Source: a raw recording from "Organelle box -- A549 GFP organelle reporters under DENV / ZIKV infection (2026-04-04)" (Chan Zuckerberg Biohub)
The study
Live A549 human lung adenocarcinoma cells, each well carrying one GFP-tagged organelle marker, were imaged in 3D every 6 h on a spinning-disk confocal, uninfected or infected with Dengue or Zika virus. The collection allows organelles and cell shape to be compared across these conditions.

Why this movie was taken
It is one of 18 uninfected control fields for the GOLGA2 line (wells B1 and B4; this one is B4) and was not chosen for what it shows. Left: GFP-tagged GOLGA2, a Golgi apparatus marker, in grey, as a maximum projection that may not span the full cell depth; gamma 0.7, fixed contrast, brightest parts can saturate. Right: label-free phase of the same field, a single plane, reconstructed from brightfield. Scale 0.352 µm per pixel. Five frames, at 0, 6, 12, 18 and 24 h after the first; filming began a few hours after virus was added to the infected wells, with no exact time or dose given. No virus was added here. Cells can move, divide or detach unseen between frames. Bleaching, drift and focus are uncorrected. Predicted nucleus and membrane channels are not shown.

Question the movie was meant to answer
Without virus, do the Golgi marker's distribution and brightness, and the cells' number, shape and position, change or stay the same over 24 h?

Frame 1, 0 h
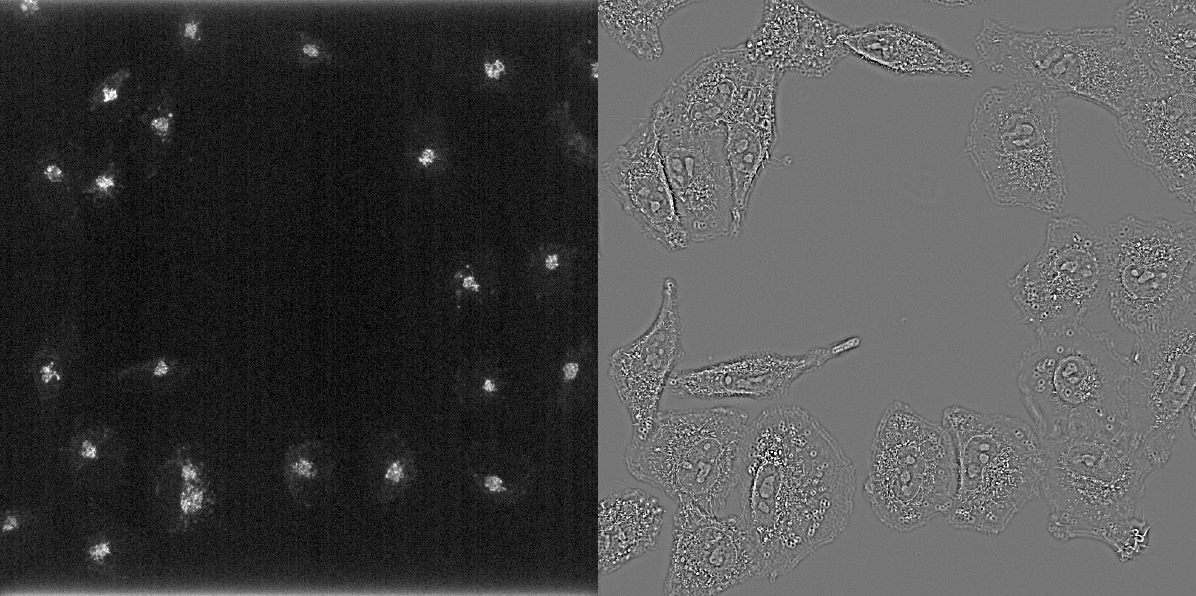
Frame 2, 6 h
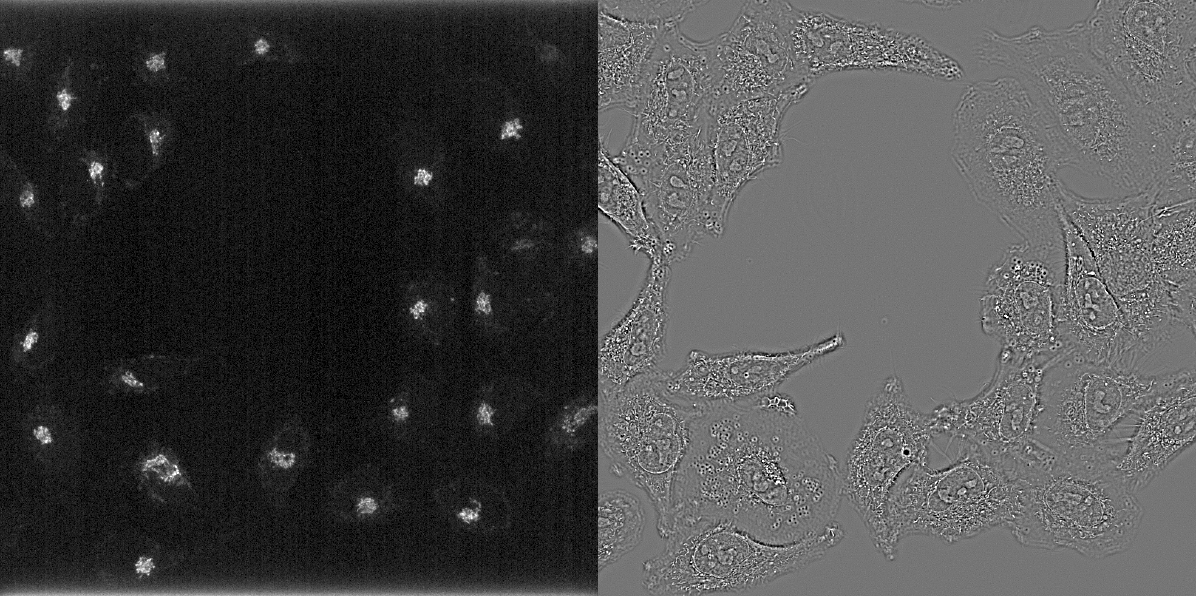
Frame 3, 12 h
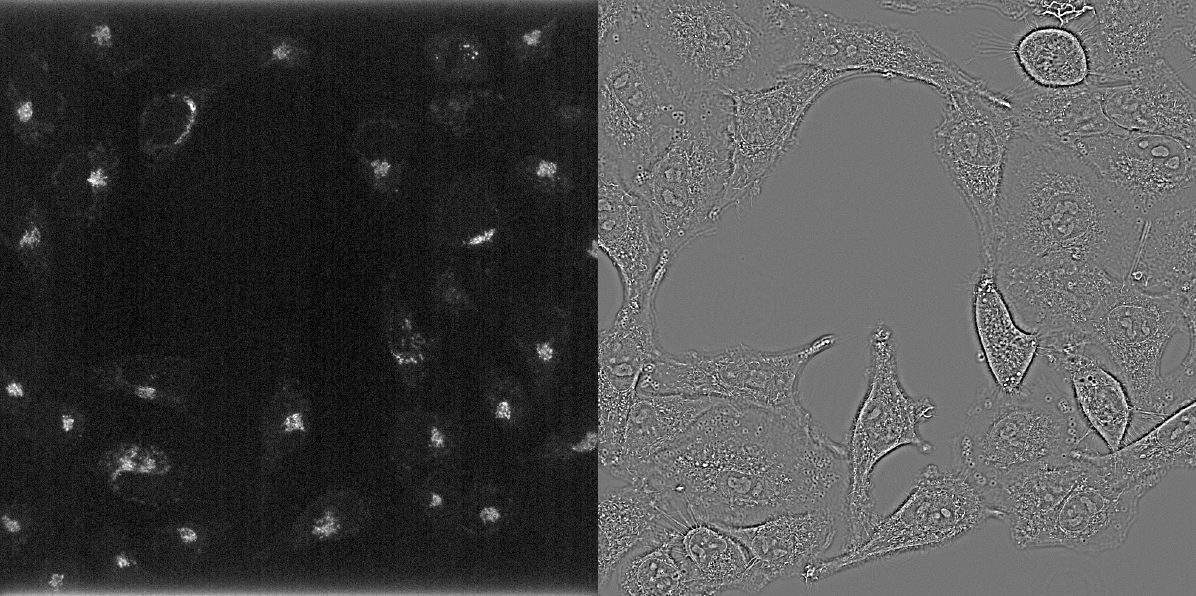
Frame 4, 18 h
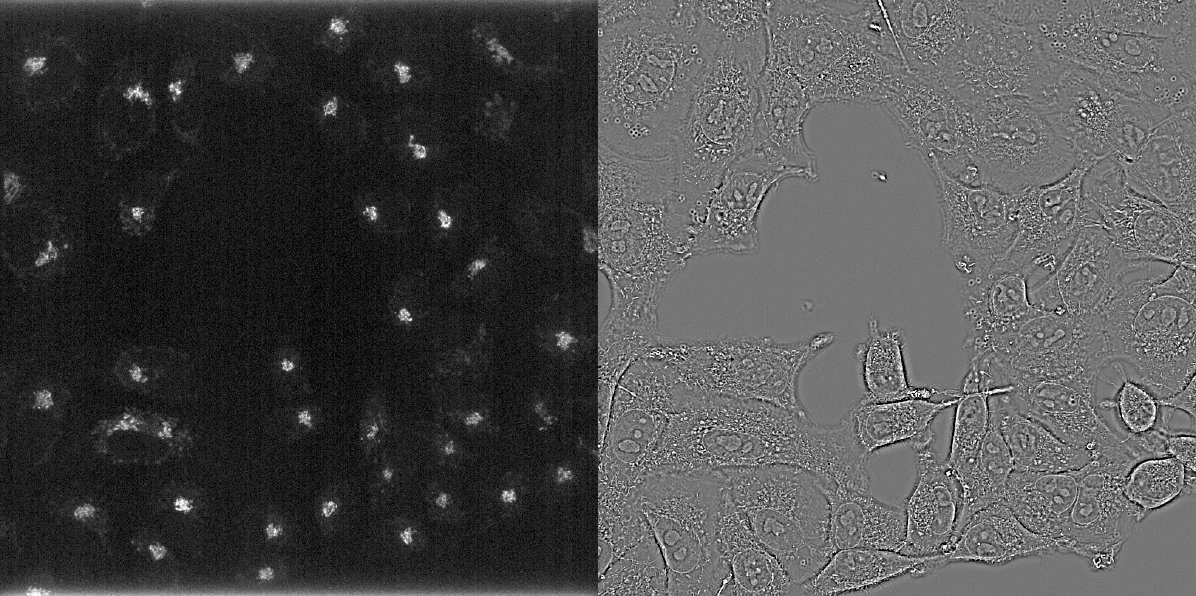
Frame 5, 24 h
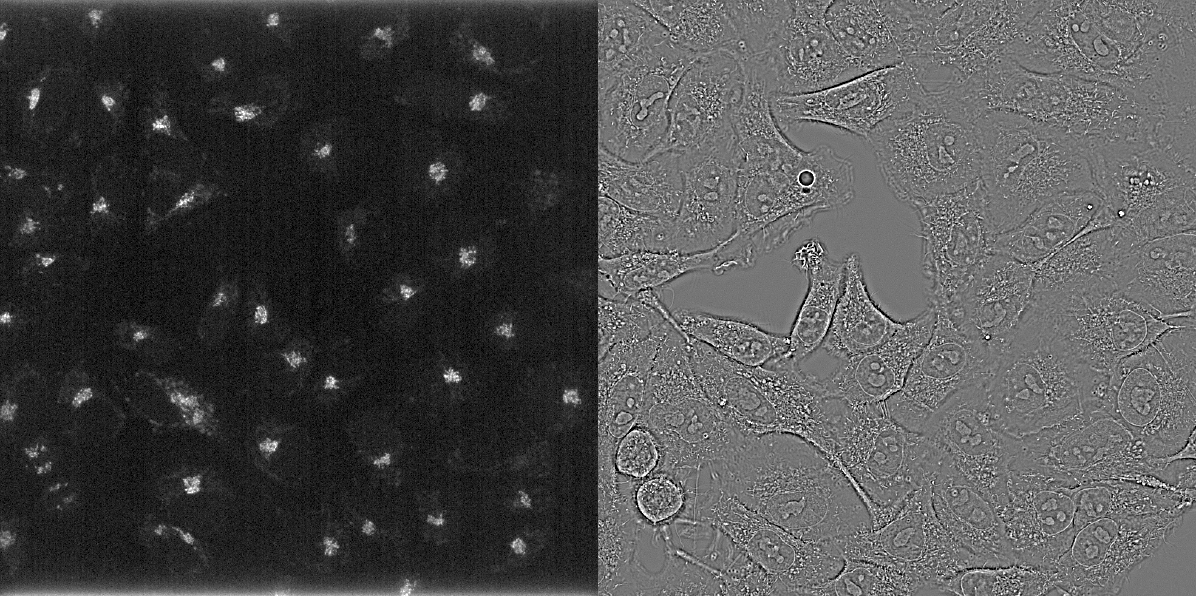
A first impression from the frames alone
An oversized Golgi changes layout repeatedly in a cell that does not visibly divide. Seen: GOLGA2 goes from two lobes with fragments (0 h), to an open ring-like ribbon (6 h), a patchy cluster (12 h), two clusters plus fragments encircling one nucleus (18 h), and one patchy mass with outlying fragments (24 h). Neighbours keep small, compact Golgi. Inference: the cell may carry extra DNA or extra centrosomes, so that several microtubule organisers compete for the ribbon, or it may have a long-lasting gathering or linking defect. The single nucleus of ordinary outline does not favour failed division but does not exclude extra DNA. Identity between frames rests on Golgi size and position.

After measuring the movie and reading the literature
One uninfected cell shows an oversized Golgi throughout
In an uninfected lung cancer cell culture, what is probably one cell, with a nucleus of ordinary outline, showed a Golgi covering three to five times the usual area in all five frames over 24 hours, with two loosely joined lobes that moved apart and together, for reasons these images cannot reveal.

Three tests that would decide the cause cannot be run here: DNA content, centrosome number and full-depth Golgi volume. The finding is therefore a description of one cell.

Most cells in this uninfected field gather their Golgi into one compact mass. One cell in the lower-left island has a Golgi 3.4 to 5.0 times the frame median in area, and 2.8 to 3.9 times in summed signal, in five of five frames. Each time it is the largest of 21 to 44 objects. Its pixels are no brighter than its neighbours', so the excess lies in area. A maximum projection can inflate a flat cell's Golgi, but the area did not fall when this cell later narrowed.

The reported repeated changes of layout hold only in part. Allowing for size, spread passes the control 95th percentile only at 18 h, in one of five frames, though solidity is also low at 18 and 24 h. Two foci appear in all five frames, clearly split only at 18 h. This is less distinctive than it looks: 10 of 25 other large control objects have two or more foci, and 132 of 410 objects do when smoothing is scaled to size. Fragments cover more of the nuclear circumference than measured neighbours in four of five frames at the higher threshold, but not at 0 or 24 h at the lower one. Coverage was already wide at 6 h, so it is not a new event at 18 h.

Identity is good to 12 h and probable later. One nucleus is seen, with hand-fitted outlines of 195 to 253 µm² against 147 to 360 µm² for ten neighbours. This excludes gross enlargement only.

Golgi of comparable size occur in one of three other control movies, in four of 446 object-frames overall. One of those cells has two nuclei and mostly one compact mass, which hints that extra nuclei need not split the Golgi. It is a single cell.

The nearest paper opened, PMC7290758, shows Golgi spreading around the nucleus in S and G2 in RPE1 cells. That could explain the spread layouts, but less easily a size excess present from the first frame. What is left as new is one A549 example of an oversized Golgi lasting a day without visible division. The source has no paper.

The best account is a rare cell with a larger Golgi, reshaped with the cell (about 45%). Extra centrosomes or DNA, a cell-cycle delay, a linking defect and projection remain open. Ten-minute full-depth imaging with DNA and centrosome markers would separate them.

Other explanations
1. Extra DNA and/or centrosomes with two organisers. For: two foci in 5 of 5 frames; one binucleate control cell has similar signal (2.9-4.1 times). Against: nuclear outline ordinary; that binucleate cell's Golgi is mostly one compact mass (one focus at 12 and 18 h; a shallow second, saddle 0.95, at 24 h); two foci are common in large Golgi. No centrosome test possible. About 0.15.
2. Cell-cycle stage, S/G2 spreading as in PMC7290758, perhaps with a G2 delay. For: wide coverage of the nucleus, no visible mitosis. Against: size excess from 0 h and about threefold signal, more than a doubling. About 0.12.
3. Lasting linking or gathering defect, stress or senescence. For: low solidity, fragments, granule-rich cell. Against: bright foci persist; does not by itself explain extra signal. No marker. About 0.1.
4. Projection effect: a flat cell lays its Golgi out in the plane and a maximum projection then shows more area and more summed signal. For: pixel brightness is ordinary. Against: area stays high after the cell narrows; neighbours were also spread at 0 h. Not excluded without stacks. About 0.1.
5. Two overlapping cells or changed identity. Against: one nucleus seen each time, largest Golgi in place each time. Not excluded across 6-h gaps. About 0.05.
6. Higher reporter expression. Against: pixel brightness ordinary. About 0.03.
These are shares for the main cause; several could act together. A rigid body turning is unlikely, as focus separation doubles from 12 to 18 h, but tilting is not strictly excluded.

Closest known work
Nearest opened: PMC7290758 (passages read). Live RPE1 cells: compact Golgi in G1, spreading along the nuclear equator in S and G2, recompacting before mitosis; also without centrosomes. Same: arc and nucleus-encircling layouts in uninfected single-nucleus cells. Differs: RPE1, minutes-scale imaging, no oversized Golgi in the passages read. Left as new: one A549 example of a Golgi oversized in all five frames over a day without visible division; the spread layouts themselves are known.
PMC4661525 (passages read): dispersed GM130/TGN46 in senescent fibroblasts. Differs: fixed fibroblasts, no single-cell history; no senescence marker here.
PMC10413984 (passages read): review; extra centrosomes of new tetraploid cells are often lost within a few cycles. Nothing on Golgi in the passages returned.
PMC10941482 (abstract only): blocking Golgi segregation arrests cells in G2; forced mitosis gives multipolar spindles and binucleation. Differs: no layout history of an oversized Golgi.
PMC5085087 (abstract only): long-term A549 culture yields multilamellar bodies. A lead for the granules only.
PMC4046565 (abstract only): models and measures fluctuations in Golgi abundance; no layout tracking.

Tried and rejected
Saturation as cause of the size: rejected, 1% or less. Threshold choice: rejected, three thresholds agree. Field-wide dimming: median signal falls from about 90 to 62, so ratios to each frame's median were used. Brighter reporter: not supported. Two lobes as a distinctive sign: weakened after the control count. Encirclement as a new event at 18 h: not supported, already wide at 6 h. Gross nuclear enlargement: not found. The large uninfected_3 ribbon at 18 h as a repeat: not accepted; it has no counterpart at 12 or 24 h, and two compact Golgi nearby at 24 h may or may not be its daughters. The bright band at the bottom edge was excluded from object counts.
Raw-data handling: the GFP is a maximum projection that may miss depth, so area and summed signal are not volume; it can make lobes at different heights look joined or apart, and can inflate a flat cell's Golgi. Reduced size and gamma were handled by undoing gamma only. No averaging of frames was used. Six-hour sampling could hide a cell swap or division.

